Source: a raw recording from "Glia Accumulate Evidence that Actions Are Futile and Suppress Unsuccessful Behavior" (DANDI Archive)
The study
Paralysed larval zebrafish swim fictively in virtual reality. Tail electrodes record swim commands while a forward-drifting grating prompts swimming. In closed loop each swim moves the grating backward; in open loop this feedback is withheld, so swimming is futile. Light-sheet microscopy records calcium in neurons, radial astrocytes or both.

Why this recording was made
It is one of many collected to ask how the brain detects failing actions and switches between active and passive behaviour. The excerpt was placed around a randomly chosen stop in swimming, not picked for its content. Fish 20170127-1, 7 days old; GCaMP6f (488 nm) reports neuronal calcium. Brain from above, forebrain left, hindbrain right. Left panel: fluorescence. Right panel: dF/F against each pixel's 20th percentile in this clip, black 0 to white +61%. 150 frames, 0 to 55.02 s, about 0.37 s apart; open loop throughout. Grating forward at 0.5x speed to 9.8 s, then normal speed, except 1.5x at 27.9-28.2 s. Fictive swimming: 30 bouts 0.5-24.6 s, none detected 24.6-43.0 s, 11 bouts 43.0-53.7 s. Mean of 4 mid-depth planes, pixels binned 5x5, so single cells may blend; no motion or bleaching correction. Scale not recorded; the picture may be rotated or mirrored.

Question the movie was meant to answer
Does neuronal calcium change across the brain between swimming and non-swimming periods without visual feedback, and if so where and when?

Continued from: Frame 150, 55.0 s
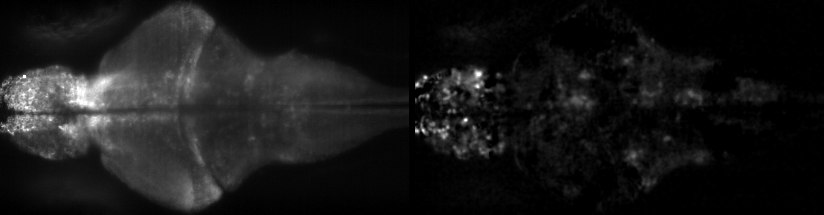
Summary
A larval zebrafish brain turns forward visual drift into swim commands, and backward visual motion normally confirms success. Here that feedback was withheld. From 0.5 to 24.6 s, a hindbrain band toward the spinal cord, a midline cluster, a crossing strand and both tectal lobes pulsed together, probably with bouts, and did not run down before swimming stopped. A midline-adjacent group farther forward did decline slowly, from about 13 s. After the stop nearly the whole brain dimmed although drift continued; the cluster outlasted the band and was almost gone by 31.8 s. The lateral cerebellar and hindbrain margins briefly brightened instead, at 25.5 to 26.2 s, and a one-sided hindbrain group ramped to a shared peak at 38.4 s before collapsing. Band and tectum returned at 43.2 s, just after swimming resumed, without visible build-up and at first weakly. From 46.5 s the brain was repeatedly displaced, and by 47.3 s, back near rest, telencephalon, midbrain, cerebellum and lateral hindbrain had all been recruited. The band pulsed on until 53.9 s and fell by 55.0 s, after the last bout.

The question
Largely answered for this fish. Neuronal calcium differs between states across most of the brain. Hindbrain band, strand and cluster, and the tectum, are high and pulsing to 24.7 s, falling at 25.1 to 27.0 s, near their minimum from about 32 to 42.8 s, and raised again from 43.2 s. The tectal change holds when the tissue is still, so displacement does not explain it. The telencephalon ignores single bouts, but its average signal falls about tenfold in passivity, leaving scattered active cells, and returns only around 47 s. A few hindbrain and rear telencephalic groups do the reverse and rise in passivity. Displacement makes single cells uncertain from 46.5 s on. The movie holds one complete passive period in one fish, averages several planes and blends cells. It cannot show what caused the stop, separate motor from failure signals, or reveal radial astrocyte activity.

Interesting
1. A one-sided hindbrain group (a lateral patch, a midline-adjacent spot and a short strand) rises only after the stop, peaks at 38.4 s and collapses before swimming resumes at 43.0 s. It may hold the passive state, or may follow gaze. I am confident of the time course, not of its meaning. Many stops imaged with eye tracking and a GABAergic marker, then silencing, would test this.

2. Cerebellum and lateral anterior hindbrain surge on both sides between 46.9 and 48.7 s with bodily displacement, then sink slowly while the band pulses. The surge is visible at rest at 47.3 and 50.2 s. It may accompany struggle-like effort, which in other work precedes passivity (PMC12265949). I am fairly confident it is neuronal, not of its cause. Motion-corrected imaging with a calcium-insensitive reference, aligned to swim vigour, would test this.

3. The forward midline-adjacent group shows little bout pulsing and loses about two-fifths of its signal between 13 and 25 s, before the stop, while the band does not decline. The cluster plateaus until 30.3 s after it. They may carry slow drive and swim history. Confidence in the courses is good, in the roles low. Aligning both groups to many stops would test this.

